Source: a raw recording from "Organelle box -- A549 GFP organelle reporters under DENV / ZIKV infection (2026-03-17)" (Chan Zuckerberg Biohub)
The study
Live A549 human lung adenocarcinoma cells, each well carrying one GFP-tagged organelle marker, were imaged in 3D every 6 h on a spinning-disk confocal, either uninfected or infected with dengue or Zika virus. The collection allows organelles to be compared across conditions.

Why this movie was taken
It is one field of an uninfected control well (A2), to set beside dengue (C2) and Zika (D2) fields with the same marker, layout and fixed contrast. Left: GFP-tagged H2BC21, marking chromatin, as a maximum projection that may not span the cells' whole depth (gamma 0.7, reduced in size; the brightest parts can saturate). Right: label-free phase of the same field, one plane, reconstructed from brightfield. Scale 0.353 µm per pixel, each panel about 210 µm wide. There are only 5 frames, at 0, 6, 12, 18 and 24 h after the first; cells can move, divide or detach unseen between them. Filming began a few hours after virus was added to the infected wells. Bleaching, drift and focus are not corrected. Fields of one well may overlap and are not independent replicates. The field was not chosen for what it shows.

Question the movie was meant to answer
Without virus, how do the number, arrangement and shape of the cells, and the appearance of their chromatin, compare from frame to frame over 24 h?

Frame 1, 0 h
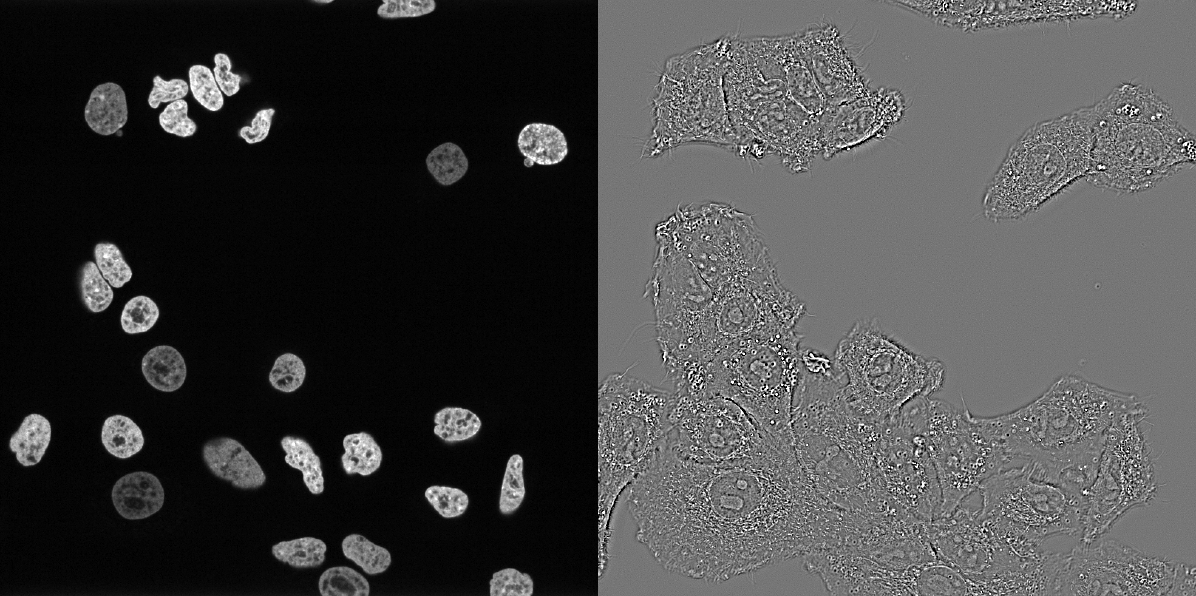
These A549 cells are lung adenocarcinoma epithelium, which grows as flat, adherent islands that spread and divide into open space. H2BC21 is a core histone H2B built into nucleosomes, so its GFP tag follows the chromatin: interphase texture, mitotic condensation, or the shrinkage and fragmentation of dying nuclei. Without virus, the field provides the baseline for growth, movement and nuclear form against which dengue and Zika wells can be read.

The culture is now subconfluent and in interphase. Roughly 28 nuclei, some cut by the edge, sit in a large sheet and smaller islands separated by bare substrate, and thin projections at free margins suggest adhesion or retraction fibres. No nucleus shows condensed mitotic chromosomes. Chromatin forms a fine mesh with brighter foci, probably compact heterochromatin, around dark holes; the larger ones match nucleoli seen in phase, where little chromatin lies.

The population is uneven. Some large nuclei are dim, perhaps from lower tagged-histone expression or chromatin spread through more volume. The upper island holds folded, lobed nuclei, and two nuclei carry small adjacent bodies resembling micronuclei or blebs. Such irregularity is common in cancer lines, so here it cannot be blamed on infection.

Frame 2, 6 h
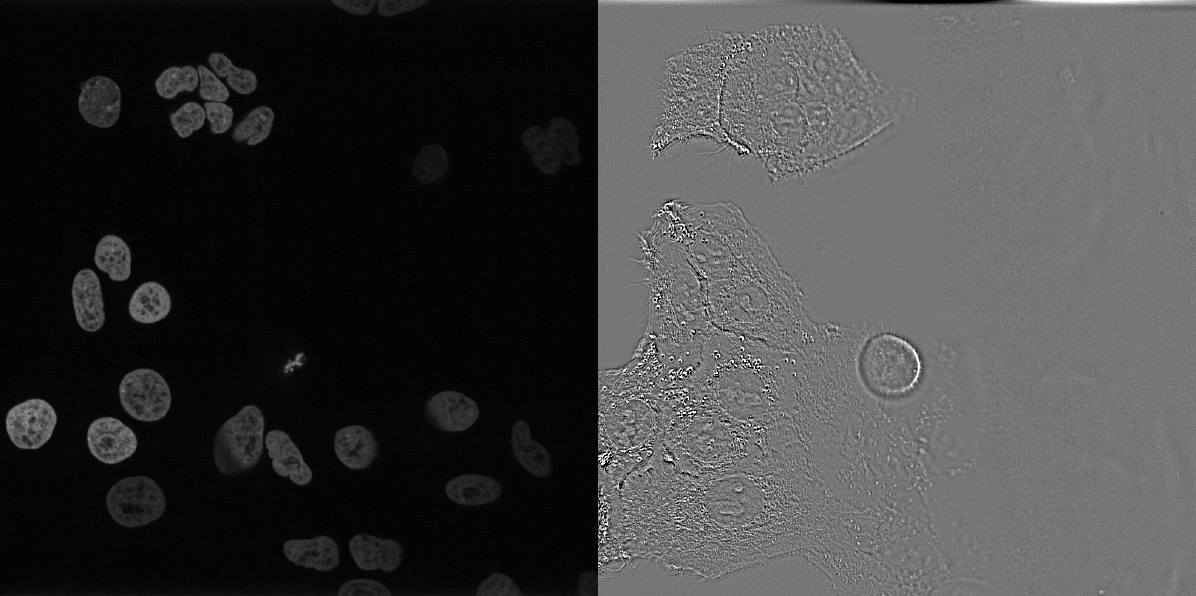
One cell has left interphase and is probably in mitosis. The cell at the sheet's free margin, previously flat with an ordinary interphase nucleus, is now a smooth sphere, and its H2BC21 signal has collapsed into a small, lumpy bar. Condensed chromosomes near metaphase fit best, although the projection may capture only part of this taller cell. Early apoptosis is less likely without blebbing.

The upper island has gained a nucleus. Two small neighbours near its centre are probably daughters of a division completed between frames. Another nucleus there has smoothed from folded to oval as its cell spread, and several nuclei in the main sheet are wider, consistent with growth or flattening. The far-right nucleus now looks multilobed; two touching daughters of a recent division, overlapping neighbours or an aberrant division could each explain this.

H2BC21 dims unevenly: most nuclei on the side still sharp in phase keep about a third to nine-tenths of their signal, whereas those where phase detail vanishes keep only a tenth to a fifth. A gradient across the field points to a tilted or displaced focal plane rather than bleaching or chromatin loss. Nuclei remain where phase detail vanishes, so those cells have not detached.

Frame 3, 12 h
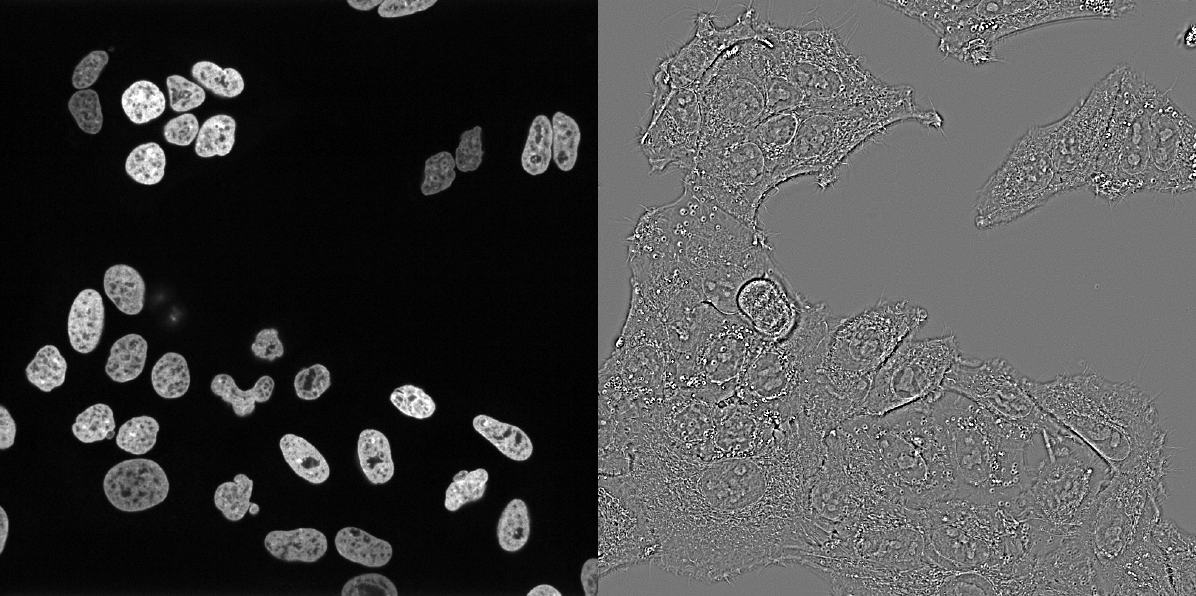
The population is proliferating: nuclei rise from about 30 to about 40, though some at the edges may have migrated in. In the upper island, the large dim nucleus has given way to two smaller, similarly dim ones, as expected if daughters share one cell's tagged-histone level; the dim nucleus on the right is likewise now a pair. The mitotic cell at the free margin has probably finished dividing, since two flattened cells with small nuclei lie nearby.

Another cell, on the main sheet, is rounded and probably in anaphase or early cytokinesis. It is elongated with a slight waist, and two faint H2BC21 blurs lie about 9 µm apart along its long axis, one in each half, as separating chromosome sets would. They are faint probably because the tall cell holds its chromosomes above the captured depth. Death is less likely without blebbing.

Spreading cells now bridge the gap between upper island and sheet, and cell cover has grown from about 58% of the field at the start to about 69%. A three-lobed nucleus and another with a micronucleus-like body suggest occasional missegregation without virus.

H2BC21 brightness and phase detail both recover, as expected after a focus loss. The multilobed far-right nucleus now resolves as two, possibly overlapping neighbours or daughters.

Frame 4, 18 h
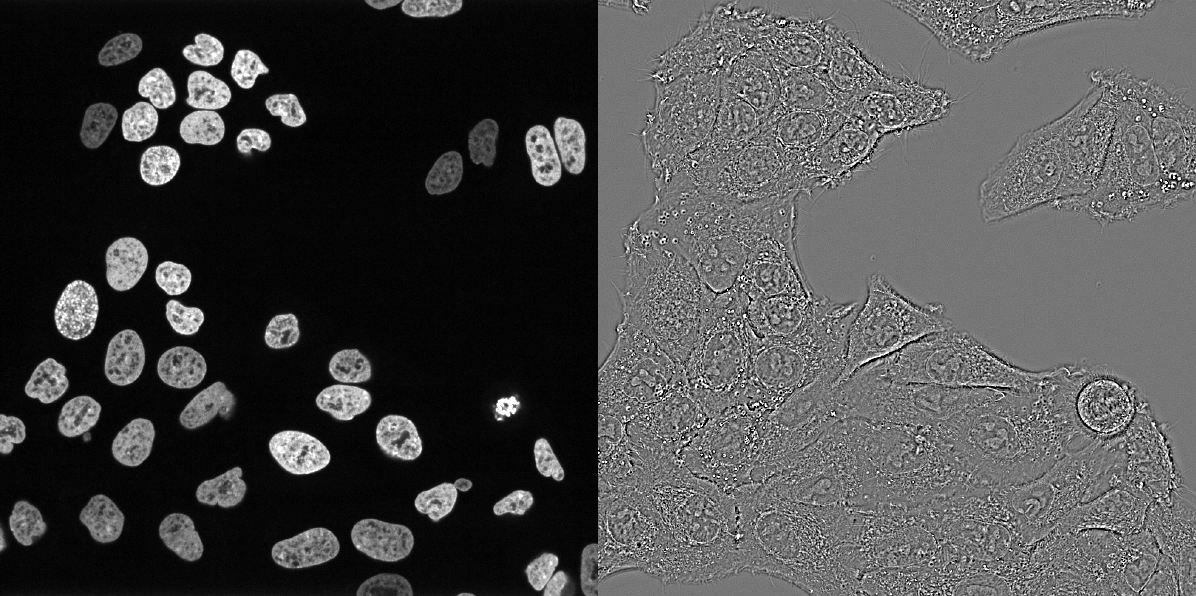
The culture keeps proliferating: nuclei rise from about 40 to nearly 50, partly perhaps by migration at the edges. The 12 h rounded cell most likely completed mitosis. Its two faint H2BC21 blurs have given way to two small, bright nuclei in flattened cells at the same site, which makes death unlikely.

Another cell has now rounded at the free margin. Its nuclear outline is gone and its chromatin forms a compact, bright, lumpy ring around a dark centre, which fits prometaphase chromosomes or a metaphase plate seen end-on. The upper island goes from eight nuclei to eleven, several of them small or indented as in recent daughters. In the main sheet, the large dim nucleus is replaced by smaller dim ones, probably its progeny.

One interphase nucleus at the left has turned finely granular, possibly early prophase condensation. The three-lobed nucleus is no longer recognisable; a folded one nearby may be it. Lobed nuclei and micronucleus-like bodies persist without obvious cell loss, so these cells seem to tolerate them.

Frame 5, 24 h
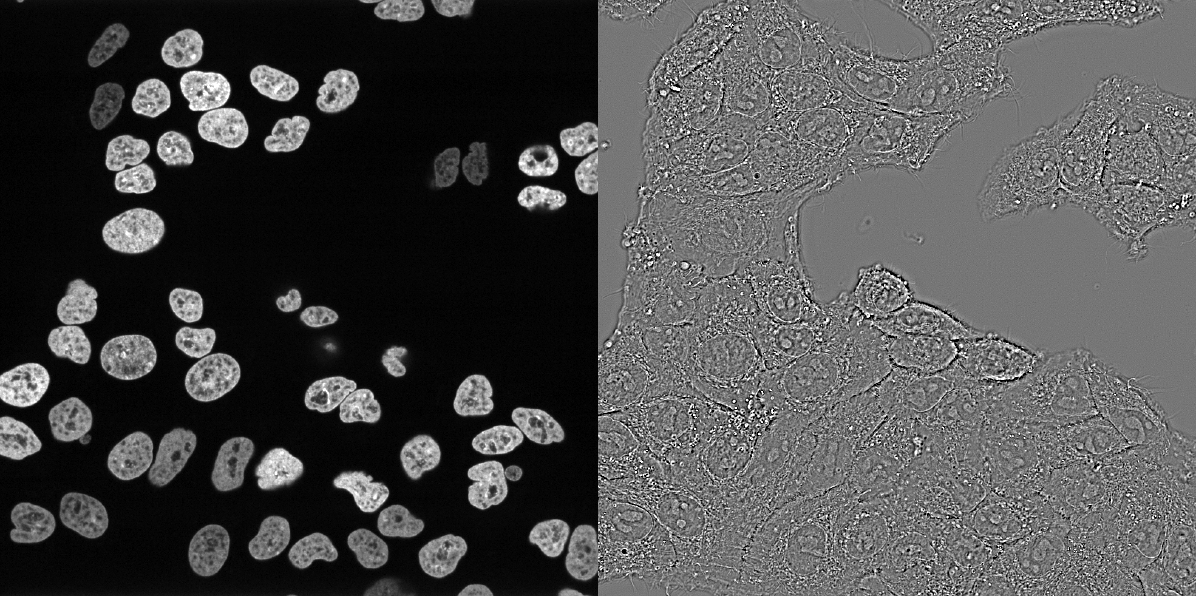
The uninfected culture keeps dividing and closing gaps: nuclei rise from just under 50 to about 57, roughly double the start, near A549's usual doubling time of about a day (23.6 h in one untreated culture, PMC7781920), though edge migration may contribute. The rounded marginal cell has given way to flattened cells with similar nuclei, so it probably divided. Two smaller nuclei replace the finely granular one, supporting the prophase reading. In the main sheet, two bright, ragged nuclei now lie near the place of the large bright one and are probably its daughters. The far-right pair is now four, with a new cell boundary between two of the nuclei, so division is the simplest reading.

The upper island has spread to meet the cells above it. Along the sheet's concave margin, two spread cells have given way to four compact, thick ones. Three have small or notched nuclei whose H2BC21 is nearly as dim as in the previous two; the fourth shows only a faint blur, although phase shows its nucleus, which probably lies above the captured depth. Both cells have probably divided and their daughters are still respreading. Contraction or arrival of neighbours is possible, and nothing shows blebbing or fragmentation.

No nucleus is clearly mitotic. Two micronucleus-like bodies remain beside their nuclei, so such irregularity is baseline here, not viral.

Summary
Uninfected A549 epithelium grows by a repeating cycle: flat interphase cells round up, condense their chromatin, divide and respread, and the daughters help close open substrate. H2BC21 follows this because the tagged histone sits in nucleosomes. At 0 h, about 28 interphase nuclei occupied a sheet and separate islands. One cell had rounded by 6 h with condensed, probably metaphase, chromatin; another at 12 h was elongated and waisted around two separated H2BC21 blurs, probably anaphase; and a third at 18 h had prometaphase- or metaphase-like chromatin. In each case, flattened cells or small nuclei at the site one frame later make completed division likely. Three mitotic cells among roughly 200 nuclear views suits a short mitosis: A549 cells carrying H2B-GFP took about 30 min from mitotic entry to anaphase in other work (PMC3180452). Nuclei reached about 40 at 12 h, nearly 50 at 18 h and about 57 at 24 h. Spreading cells joined the upper island to the sheet by 12 h and to the cells above by 24 h.

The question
Partly. Without virus, nuclei roughly doubled (0 to 24 h), cell cover rose from about 58% of the field to 69% at 12 h, 74% at 18 h and 80% at 24 h, and cells stayed mostly flat, apart from rounded cells at 6, 12 and 18 h and four compact marginal cells at 24 h, probably new daughters. Interphase chromatin kept its mesh, foci and nucleolar holes, with lobed and micronucleus-like forms as baseline. The 6 h frame suits chromatin intensity and phase comparison poorly because focus was lost unevenly across the field. Six-hour gaps hide lineages, brief deaths and edge migration. One field cannot establish well-to-well variation, and this field alone gives no measure of a viral effect.

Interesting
1. Dim nuclei are replaced by similarly dim pairs (upper island and right, 12 h; main sheet, 18 h). Tagged-histone level may be inherited through division, so brightness could mark lineage. Fairly confident; test by tracking every 10 minutes and measuring summed intensity through the full nuclear volume.

2. Lobed nuclei and micronucleus-like bodies recur without obvious loss of their cells. This may reflect chromosome missegregation tolerated by a cancer line. Moderately confident that these are micronuclei, less so about their origin; test with DNA, lamin and centromere staining, and by comparing untagged A549 to exclude a tag effect.

3. Some lineages may divide twice within the day. One far-right nucleus at 0 h is replaced by two at 12 h and four at 24 h; the pair's summed H2BC21 rose by nearly half between 12 and 18 h, as replicating nuclei would, whereas the neighbouring dim pair gained none and stayed two. This needs no unusually short cycle, since the divisions could lie up to 24 h apart. The marginal cell in mitosis at 6 h seems to have left two cells that became four by 24 h, which would need a cycle under 18 h, shorter than the 19 to 24 h doubling times reported for A549 (PMC6039982, PMC7781920). Moderate confidence for the first, low for the second because neighbours could have moved in; test with a wider field, frequent imaging and a FUCCI cell-cycle reporter.

